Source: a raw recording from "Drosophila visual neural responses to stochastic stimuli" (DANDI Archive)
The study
The authors altered ion channel expression in single cell types of the fly motion-detection circuit, asking how the timing of excitatory and inhibitory inputs relates to the speed tuning of the direction-selective cells T4 (light edges) and T5 (dark edges).

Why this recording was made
It is one of many from flies viewing visual stimuli. By its label (T4T5_GC6f_Slo), this female is a genetic control: a slo overexpression transgene with no target cell type. T4 and T5 in the optic lobe of the living fly carry GCaMP6f, brighter when calcium rises; two-photon imaging, 930 nm. Left: fluorescence, fixed contrast. Right: dF/F against each pixel's 25th percentile in this clip, -41.5% (black) to +418.7% (white), dim pixels damped. Clip: 0 to 59.69 s, 195 frames, about 0.31 s apart, each averaging 4 raw frames (raw frames 1-780 of 12762), assuming the stated 13 Hz; a conflicting 3 Hz header is taken as an error. Smoothed 1 px, enlarged 2x. Averaging blurs fast events. Stored frames appear already motion-corrected, so black margins and jumps can occur; bleaching is uncorrected. Stripes or uniform flicker are probably stray stimulus light. Stimulus identity and timing, scale and orientation are not recorded. The clip was not chosen for its content and may be uneventful.

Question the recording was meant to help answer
How do calcium signals in T4 and T5 of this control fly vary over time and place during the visual stimulus session?

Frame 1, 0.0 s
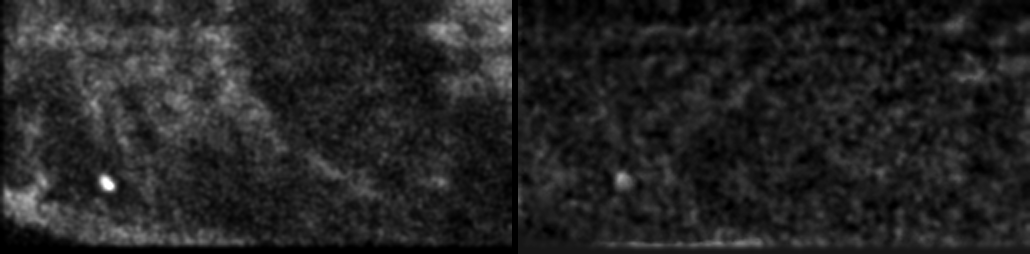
T4 and T5 are the first strongly direction-selective neurons of the fly's motion pathway. Each T4 dendrite in the medulla compares inputs about light edges from neighbouring points in visual space, and each T5 dendrite in the lobula does the same for dark edges. In other work, offset timing of excitation and inhibition makes one direction depolarise the cell best, and the axons of four subtypes sort into four lobula plate layers by preferred direction. Calcium entering these neurites brightens GCaMP6f. The slo transgene encodes a calcium-activated potassium channel, but with no target cell type it should stay silent, so this fly should report ordinary tuning.

At the start, most of the labelled neurites are near their resting calcium level: faint GCaMP6f outlines a broad neuropil, a thin oblique tract and a patch across a dim gap, while dF/F is low and grainy almost everywhere. The broad region is probably lobula plate or another T4/T5 neuropil, and the tract probably bundled neurites, though orientation is unknown. One compact, intense spot is modestly above its own baseline; it could be an active varicosity or a non-neuronal fluorescent body. The raised strip at the lower border is probably a registration edge, not calcium.

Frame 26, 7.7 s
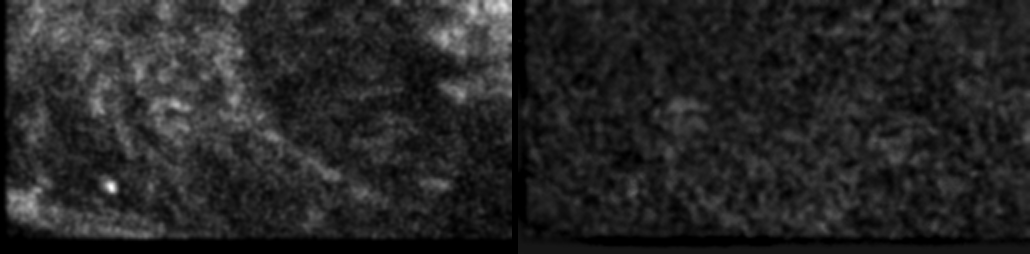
T4 and T5 in the broad neuropil and tract stay close to resting calcium through these first seconds. That fits cells that, in other work, respond weakly unless an edge moves their preferred way; the stimulus timing is unknown.

The exception is one short process just beyond the far end of the tract. Its signal flickers up several times, climbs to more than 350% above baseline at about 5.5 to 5.8 s, and has lost most of that by 7.7 s. At the peak the compact spot is no brighter than before and the patch across the gap keeps its appearance, so calcium in a varicosity and its neurite is more likely than brain movement. Several bouts over a few seconds suggest repeated or sustained calcium entry, though a steadily bright process moving into the plane is not excluded.

The compact spot gains only slightly, at about 1.2, 3.7 and 6.5 s and often as a one-sided crescent, as expected if the brain shifts a little; an active varicosity is therefore less likely there. By 7.7 s a small cluster of neurites in the broad neuropil is faintly raised, perhaps weak local calcium entry.

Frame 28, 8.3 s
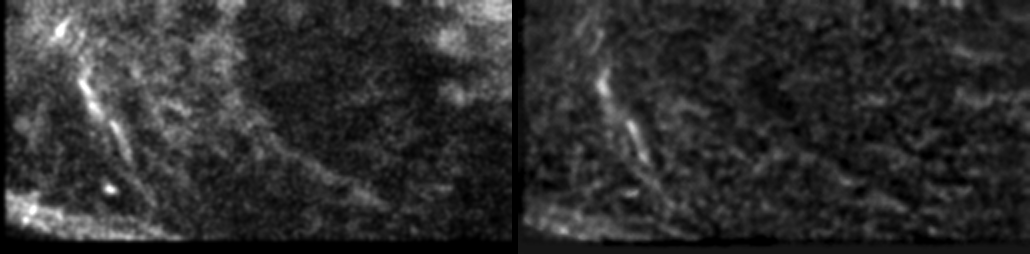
A set of thin, nearly parallel neurites on the side of the broad neuropil away from the tract now gains signal strongly, the first shared rise among several labelled processes. At 8.0 s a hooked group of neurites, where the weak rise was seen at 7.7 s, brightens together with the fibres, which already average about 70% above baseline. By 8.3 s the hook has largely faded, while the fibres have risen further, to about 100%, and a patch at their far end begins to rise.

This order could reflect T4/T5 neurites depolarising in turn as an edge crosses their neighbouring receptive fields, with voltage-gated channels probably admitting the calcium. The hook's loss within about 0.3 s is possible for GCaMP6f. A small shift of the brain is visible, since the compact spot gains on one side only, but the patch across the gap keeps its appearance and similar small shifts earlier brought up no fibres. Movement alone is therefore a weak explanation.

The tissue at the lower border also brightens internally, so it probably includes labelled neurites, not just the registration edge suggested earlier.

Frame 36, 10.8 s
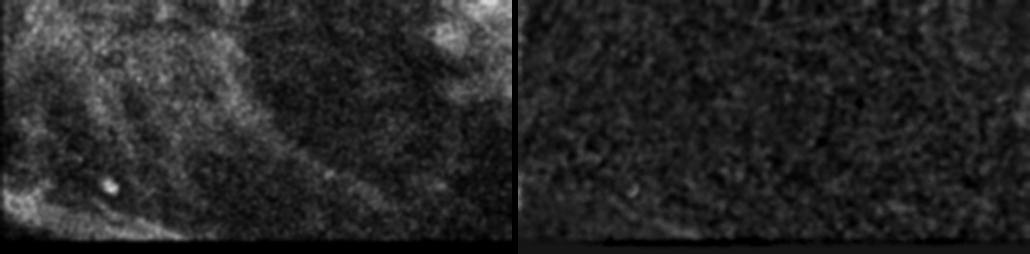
The active T4/T5 neurites return to resting calcium over about two seconds, but not together. The parallel fibres hold 85 to 100% above baseline until 9.2 s, fall by more than half between 9.2 and 9.8 s, and are near rest by 10.2 s. The patch at their far end peaks at about 8.6 s together with the lower border tissue and fades first. Meanwhile a separate patch beyond the tract, inside the dim gap, rises from 8.9 s, is strongest at 9.5 s and sinks by 10.5 s.

The fibres stay up longer than GCaMP6f takes to decay after a brief event, so calcium entry was probably sustained or repeated there before pumps and exchangers cleared it. Staggered foci fit cells whose receptive fields are reached at different times by a moving edge, though without stimulus timing this is a guess.

Movement explains the fibres poorly: the compact spot's crescent is weak at 9.5 s while a fibre is bright, and clear at 10.2 s when the fibres are silent.

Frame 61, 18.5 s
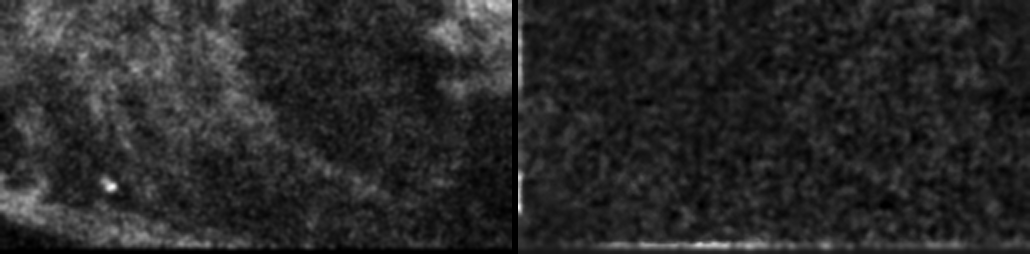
A patch of calcium now travels through the T4/T5 neurites, from the outer tract into the broad neuropil, in about 1.5 s. At 11.4 s the outer tract is faintly raised; at 11.7 and 12.0 s a compact, two-lobed arbor beside the tract stands far above baseline with thin fibres leading toward the lower border. By 12.3 s the arbor has faded and a cluster of varicosities in the broad neuropil is bright instead; the signal moves deeper at 12.6 s, is a haze at 12.9 s and is gone by 13.2 s. Each site loses half its signal in about 0.3 s.

A sweep this orderly is what an edge moving across visual space should produce: these neuropils map the visual field, so neighbouring cells are driven in turn. Spread of voltage within one small neuron would take milliseconds, not a second. Movement is a weak explanation, because the patch across the gap and the compact spot keep their appearance throughout.

Apart from a faint thin fibre that lingers to about 14.5 s, nothing recurs until 18.5 s, so any stimulus then probably failed to drive these neurites. The persistent line along the lower margin is probably a registration edge from slow drift.

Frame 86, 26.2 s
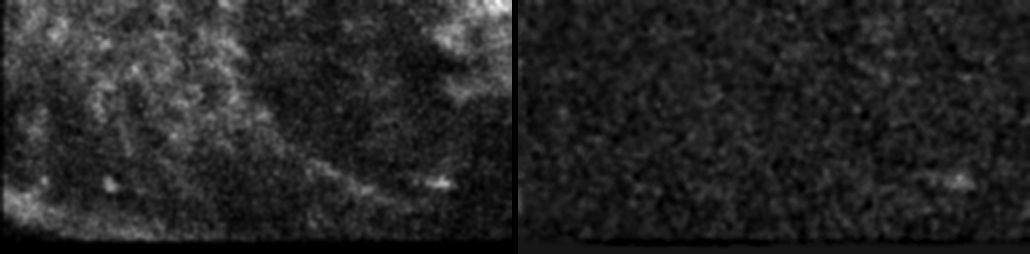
A second patch of calcium sweeps through the T4/T5 neurites along the same route as the one at 11.4 to 12.9 s. The population is quiet from 18.5 to 23.1 s. At 23.4 and 23.7 s the outer tract rises; at 24.0 s the signal lies nearer the broad neuropil, and at 24.3 s two varicosities there reach the top of the dF/F scale. By 24.6 and 24.9 s a ring of varicosities deeper in the neuropil is bright; it is faint at 25.2 s and back at rest by 26.2 s. The second sweep again takes about 1.5 s and largely overlaps the first one's territory.

The same order twice makes chance or spontaneous firing unlikely: an edge moving in one direction is probably driving neighbouring cells in turn. Whether the two edges had the same contrast is unknown.

The short process beyond the tract's end reaches more than 350% above baseline at 23.4 s, as the sweep starts beside it, is low from 24.0 to 25.2 s, and rises again from 25.5 s. A second small spot beside the border at 23.7 s shows that the brain shifted slightly, but the patch across the gap keeps its appearance while the sweep runs, so a focus change explains it poorly.

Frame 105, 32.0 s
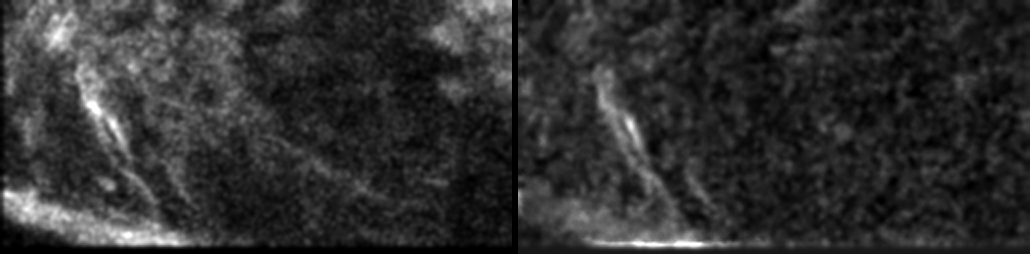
T4/T5 neurites on the side of the broad neuropil away from the tract brighten strongly, for the second time. The parallel fibres are at rest at 31.4 s, about 100% above baseline at 31.7 s and about 140% at 32.0 s, with a fainter strand beside them. The border tissue and the patch near the fibres' far end rise too. The same set rose together from 8.0 s, so the same few cells are probably driven again, about 24 s later, which hints at a repeating stimulus. Calcium entering through voltage-gated channels could fill connected neurites within one 0.3 s step.

A small movement accompanies the rise: at 32.0 s the compact spot dims and the tract looks fainter. It probably does not cause it, because the fibres are already bright at 31.7 s with the spot near its usual brightness, and the spot dimmed about as far at 26.2 s with no fibres appearing.

Before this the neuropil and tract stay near rest, but the short process beyond the tract stays raised, peaks near 27.4 to 27.7 s and is at baseline by 28.9 s, while the compact spot remains visible throughout. The two are therefore independent, and prolonged local calcium in this process is likely.

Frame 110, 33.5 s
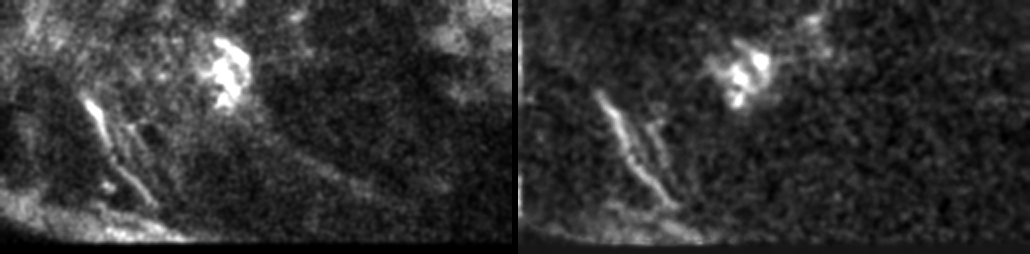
A compact cluster of T4/T5 varicosities, in the part of the broad neuropil that borders the dim gap, takes up calcium abruptly. It is at rest at 32.9 s, the rim farthest from the tract rises at 33.2 s, and by 33.5 s several lobes and the thin neurites joining them stand far above baseline, with a weaker patch beyond, inside the gap. Strong depolarisation probably opened voltage-gated calcium channels in branches of neighbouring cells. The spread from the far rim toward the tract could mean an edge crossing adjacent receptive fields. This cluster lies closer to the gap than those at 12.3 and 24.6 s, so it probably involves different cells, perhaps in another layer. The tract looks much the same from 32.9 to 33.5 s, so a focus change explains it poorly.

The parallel fibres peak near 200% above baseline from 32.3 to 32.9 s and are still about 175% at 33.5 s. So long a plateau suggests sustained or repeated calcium entry. The patch across the gap keeps its appearance at most of these times, so movement may rearrange the finest strands but need not explain their brightness. The fibres rose more than a second before the cluster, so the two probably do not share one brief input.

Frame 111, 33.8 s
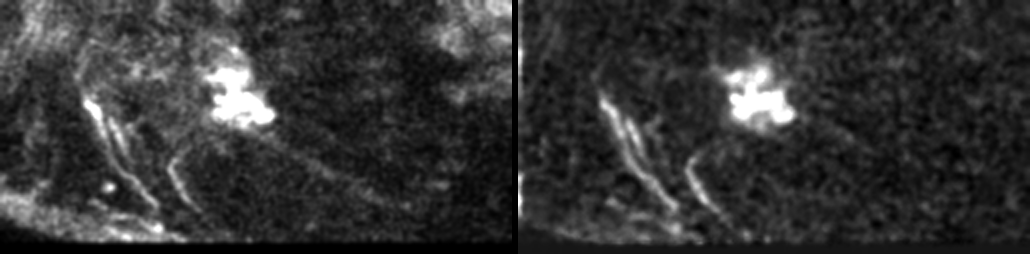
The calcium response spreads and strengthens: within about 0.3 s the T4/T5 varicosities bordering the dim gap fuse into a dense patch at the top of the dF/F scale, so its true peak cannot be read. Recruitment is toward the tract, with lobes lighting up there while the rim farthest from the tract and the weaker patch beyond it fade. This continues the order seen from 33.2 s, and strengthens the idea that an edge is driving neighbouring cells in turn.

A kinked neurite, only slightly raised at 33.5 s, now stands out at about 160% above baseline between the cluster and the lower border, with a faint segment pointing toward the cluster. It could be a process of one of the active cells filling with calcium, or of a separate cell driven at about the same time.

The parallel fibres hold their place and brightness, and the patch across the gap is unchanged, so neither a sideways shift nor a large change of depth accounts for the spread.

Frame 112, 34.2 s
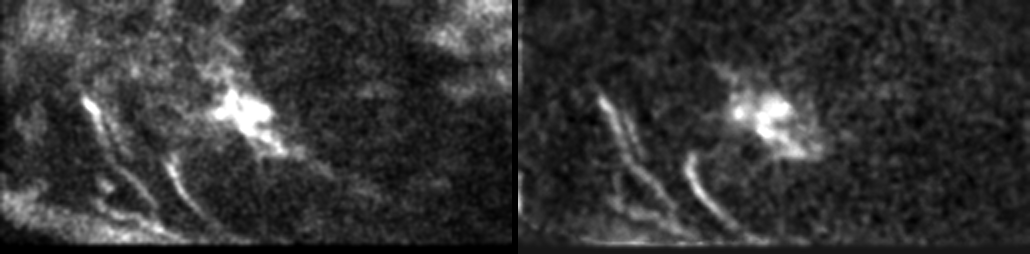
The varicosities bordering the dim gap are already losing calcium while the response moves further toward the tract. The lobes lit first have nearly gone and much of the middle has dropped below the top of the dF/F scale, but signal now runs into the start of the tract, which was near baseline at 33.8 s. Clearance in the first-active branches, with later entry in those nearer the tract, fits neighbouring T4/T5 cells being driven in turn. This is the reverse of the sweeps that began at 11.4 and 23.4 s, which ran from the outer tract into the neuropil. Such a fast drop is plausible for GCaMP6f.

The kinked neurite strengthens to about 215% above baseline and lengthens toward the lower border as the cluster fades, and its faint link to the cluster is no longer visible. It may therefore belong to a separate, later-driven cell.

The parallel fibres begin to fall, from about 175 to 125%. The compact spot is dimmer but still present, and the patch across the gap is unchanged, so little of this needs a shift in depth.

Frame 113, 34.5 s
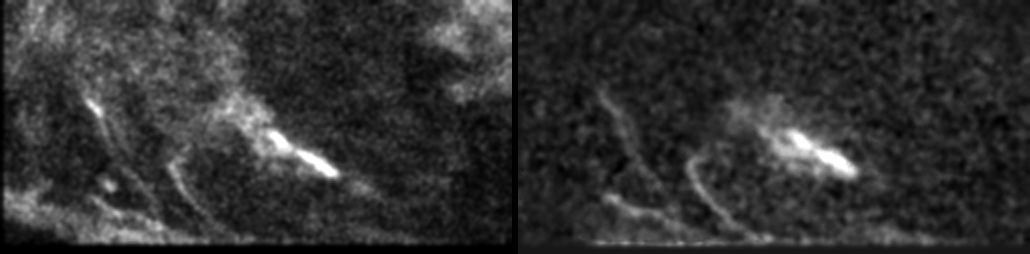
The calcium signal leaves the varicosities and now sits in T4/T5 neurites inside the tract. The former cluster has dropped to a faint haze, while two smooth, elongated segments lying end to end along the tract reach the top of the dF/F scale; the tract beyond them stays near baseline.

Electrical spread within one small neuron should take milliseconds, so steps of about 0.3 s make calcium rising progressively along the same neurites unlikely. Neighbouring cells driven in turn, as an edge crosses their receptive fields, fit better. The tract then is probably not just a bundle of passing fibres but a thin continuation of the same visual map.

This sweep follows a band along the edge of the dim gap, beside the band used by the earlier, oppositely directed sweeps. Adjacent lobula plate layers hold T4/T5 terminals with opposite preferred directions (PMC7069908), so these are probably two such layers. An imaging plane sliding along one oblique process could mimic a single sweep, but the patch across the gap does not change. The parallel fibres and kinked neurite dim together, consistent with calcium being cleared after their own responses.

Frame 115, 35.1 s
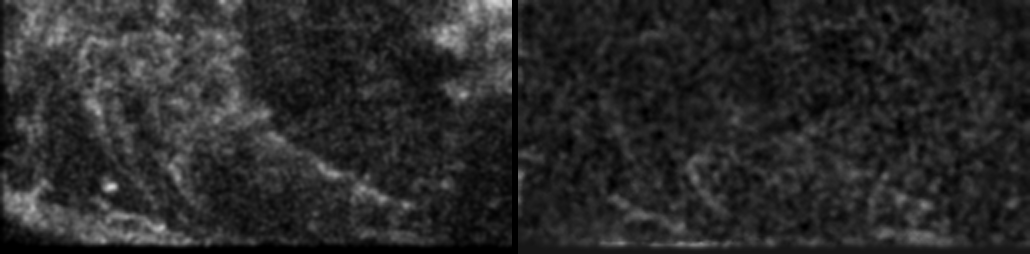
The sweep runs out along the tract and ends: at 34.8 s the remaining signal is weaker and lies further toward the tract's outer end, with a separate patch raised near the lower border below it; by 35.1 s only traces persist there. The active site has thus moved from the neuropil to the outer tract in about 1.6 s, at a fairly even pace, as expected if an edge passed over neighbouring T4/T5 receptive fields.

At each place the signal loses half its height in about 0.3 s. GCaMP6 indicators release calcium at 1 to 5 per second at 20 °C (PMC5138832), a half-time of roughly 0.15 to 0.7 s, so brief calcium entry followed by pumping and exchange can account for so fast a loss.

The compact spot and the patch across the gap look as they did during the sweep, which argues against a returning focus as the cause of the fade. The kinked neurite falls more gradually without moving, from about 120% above baseline at 34.5 s to 60% at 35.1 s, which fits calcium clearance too.

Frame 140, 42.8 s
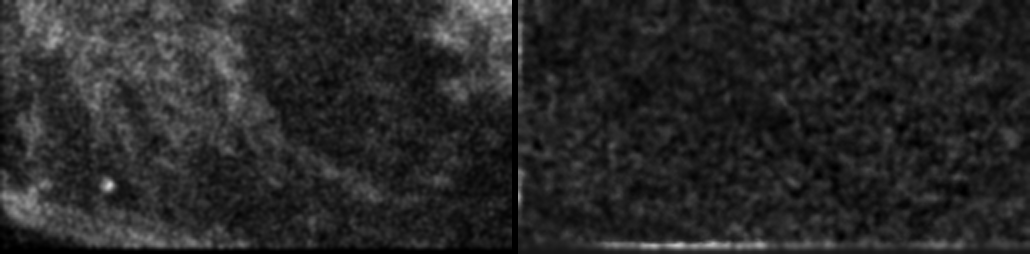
T4 and T5 fall back to resting calcium and stay there for several seconds. The parallel fibres, about 20% above baseline at 35.1 s, reach rest by 36.0 s; the kinked neurite falls from about 60 to 35% within 0.3 s and then fades slowly, to baseline by about 39 to 40 s. After that no neurite in the broad neuropil, tract or gap patch rises clearly above the grain. Either no edge moved the preferred way through these cells' receptive fields, or the stimulus paused; its timing is unknown. Inhibition could also hold such cells silent, but GCaMP6f shows it poorly.

The patch across the gap keeps the same appearance all through this fade, so the loss of the fibres and the kinked neurite is more likely calcium clearance than a change of depth.

The compact spot stays intense without gaining dF/F, which favours a steadily fluorescent body over an active varicosity.

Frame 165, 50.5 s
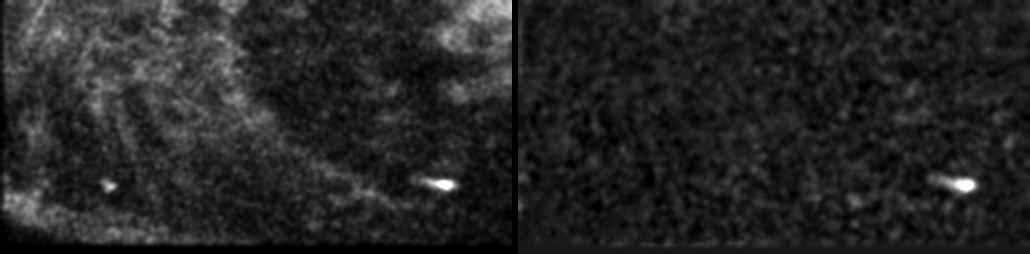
A fourth patch of calcium sweeps through the T4/T5 neurites, along the same gap-edge band and in the same direction as the strong one at 33.2 to 34.8 s. The cells are quiet from about 40 to 45.2 s. At 45.5 s the rim of the neuropil farthest from the tract rises; the signal reaches the junction with the tract at 46.2 s, the inner tract at 46.5 s, the outer tract at 46.8 s and its end at 47.1 s, and is gone by 47.7 s. It is weaker, about half as high, but keeps a similar pace. The patch across the gap keeps its appearance, so calcium explains this better than depth movement. An edge moving as it did at 33.2 s probably drove neighbouring receptive fields in turn, this time less effectively or with different contrast.

Just as the sweep reaches the tract's end, the short process beyond it jumps from about 70 to more than 350% above baseline. It then rises and falls several times and is strongest at 50.5 s, with a bright swelling tapering toward the tract. That pattern suggests a varicosity and its neurite taking up calcium repeatedly. A second spot at 49.2 s shows that the brain shifted, but this does not interrupt the process's climb.

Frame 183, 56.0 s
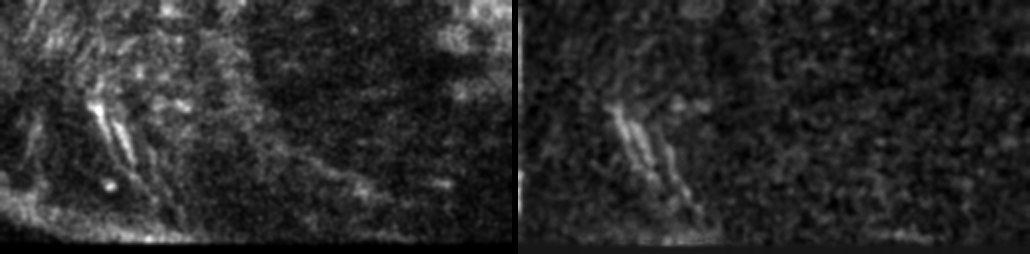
T4/T5 neurites on the side of the broad neuropil away from the tract brighten together for a third time. At 55.7 s a pair of small swellings in the broad neuropil rises, where the hook appeared at 8.0 s. At 56.0 s at least three thin, parallel fibres, at rest at 55.7 s, average almost 100% above baseline, with a slight rise in the lower border tissue. Earlier rises began at 8.0 and 31.7 s, so the spacing is about 24 s. This hints at a repeating stimulus that drives the same few cells, though three events cannot prove it.

The compact spot stays bright here and the patch across the gap keeps its place, so calcium entry explains the fibres better than a depth shift, although fine strands elsewhere also sharpen slightly.

Before this, a patch inside the dim gap rises from 52.0 s, peaks at about 300% above baseline at 52.9 s and is gone by 53.5 s, probably brief local calcium entry, since nothing around it changes. The short process beyond the tract falls steeply between 51.4 and 52.0 s, partly returns at 53.8 and 54.2 s, then fades.

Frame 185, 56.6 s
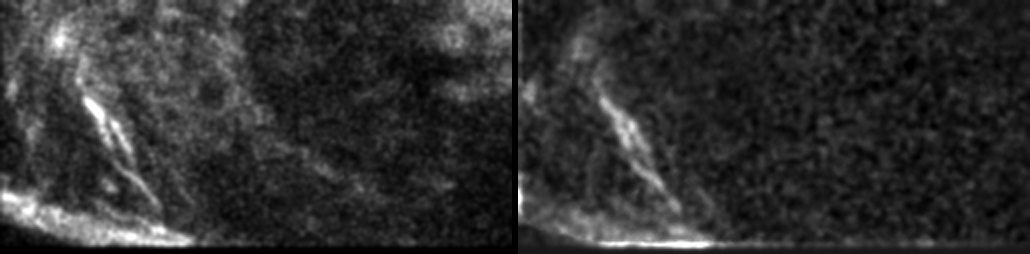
The same few T4/T5 neurites take up more calcium: over 0.6 s the parallel fibres rise from about 100 to 170% above baseline, and the two main ones link up with a thin lower segment running toward the border, while the third fades. The border tissue brightens, and by 56.6 s a hazy patch has appeared near the fibres' far end. Fibres, border and far-end patch also rose together around 8.3 and 32.0 s, so the same small set of cells is probably driven again, with calcium rising along connected or neighbouring branches.

The brain does move a little: the compact spot dims to a faint ring by 56.3 s, as it dimmed at 32.0 s, and the tract weakens. But the spot has dimmed as far at other times without any fibre lighting up, and the patch across the gap keeps its appearance here. A shift in depth may change which fine strands are seen, but it is not enough to explain the shared rise.

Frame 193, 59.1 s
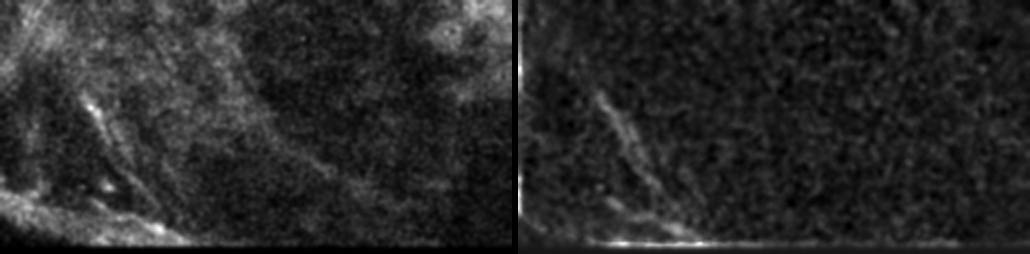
The T4/T5 neurites away from the tract hold their calcium for about another 1.6 s, then lose about half of it between 58.2 and 58.8 s. At 56.9 s two strands are bright; by 57.5 s one dominates, at about 190% above baseline on average over the fibres and continuous almost to the border. The far-end patch sharpens, peaks at 57.5 s, then fades and is gone by 58.8 s. Sustained or repeated calcium entry into linked branches, followed by clearance, could produce this, and the final drop is plausible for GCaMP6f.

The compact spot is back near its usual brightness at 57.5 s, while the fibres are at their peak, and again at 58.5 s, while they fall, so focus does not track their rise and fade. The tissue does jump at 57.5 s, and the strands keep rearranging, so movement shapes some detail; a separate strand along the border becomes clear from 58.2 s while the fibres dim. The plateau lasts about as long as the one that began at 32.0 s, which supports a third response of the same cells.

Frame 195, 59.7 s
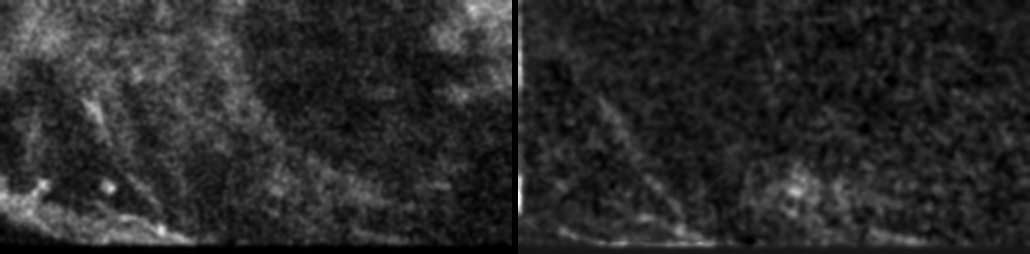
A fresh patch of calcium appears in T4/T5 neurites between the tract and the lower border as the clip ends, in tissue that was near rest at 59.1 s. At 59.4 s a faint streak and haze are raised near the tract's outer half; by 59.7 s a mottled patch with one brighter focus stands closer to the broad neuropil, and a short segment along the border rises too. The place and the order match the start of the sweep at 11.4 to 11.7 s, 48 s earlier, so an edge moving in that same direction has probably begun to drive these cells again. Whether the patch travels on into the neuropil lies beyond the clip.

The tract looks broader and more diffuse, and a second small spot appears beside the border tissue, so the brain shifts slightly. The patch across the gap keeps its appearance, which makes a different depth entering the plane the weaker explanation.

The fibres away from the tract fade further, from about 80 to 45% above baseline, with the compact spot steady, as expected while calcium is cleared.

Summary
T4 and T5 compare light-edge or dark-edge inputs from neighbouring points in visual space. In other work, a preferred edge depolarises them, calcium enters their neurites and GCaMP6f brightens. Here, labelled neurites stay near rest for most of the minute, interrupted by brief, orderly responses. Four times a patch of calcium travels across the neuropil in about 1.5 s. At 11.4–12.9 s and 23.4–24.9 s it runs from the outer tract into the broad neuropil; at 33.2–34.8 s, the strongest, which saturates the dF/F scale, and at 45.5–47.1 s it runs the other way, along a band next to the dim gap. A fifth sweep seems to begin at 59.4 s. Thin fibres on the side away from the tract brighten for one to three seconds from 8.0, 31.7 and 56.0 s. A short process beyond the tract is raised in bouts, strongest at 5.5–5.8, 23.4 and 47.1–51.4 s. Small brain movements occur, but they do not track these signals.

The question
The movie answers much of this. Signals are sparse, differ by place and repeat in time: long quiet periods (about 14.5–23.1 s and 40–45.2 s in the neuropil and tract) separate local responses, never a rise of the whole labelled population. Active sites move in sequence and each loses half its signal in about 0.3 s, as expected for retinotopic cells driven in turn by a moving edge. The timing is probably set by the stimulus: other flies of the study show responses near the same times, and one control in a similar view repeats the sweeps in the same order and directions. Direction can be read only relative to the tissue. Speed tuning and certain separation of T4 from T5 cannot, nor any slo effect from one control fly.

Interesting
1. Oppositely directed sweeps use neighbouring bands with little overlap, while sweeps of the same direction largely share a band. Adjacent lobula plate layers hold T4/T5 terminals with opposite preferred directions (PMC7069908), so these bands are probably two such layers. Confidence is moderate to high; test with gratings in the four cardinal directions.

2. Events recur about every 24 s, and the direction reverses so that the whole pattern probably repeats every 48 s. Faint stray light in the background is higher from roughly 12 to 24 s and 34 to 47 s, here and much more clearly in another fly. The sweeps at 11.4 and 33.2 s are therefore probably responses to a light edge, through T4, and those at 23.4 and 45.5 s to a dark edge, through T5. Confidence is moderate; align the remaining raw frames with the stimulus log.

3. The parallel fibres rise at each presumed light edge, whichever way the sweep then runs, but not at the dark ones. The short process beyond the tract is mostly raised around and after the dark ones. They may be processes selective for contrast polarity, the fibres perhaps T4-like, or other labelled cells; movement in depth cannot be fully excluded from one plane. Confidence is low; separate T4 and T5 drivers and a calcium-insensitive red marker would test this.

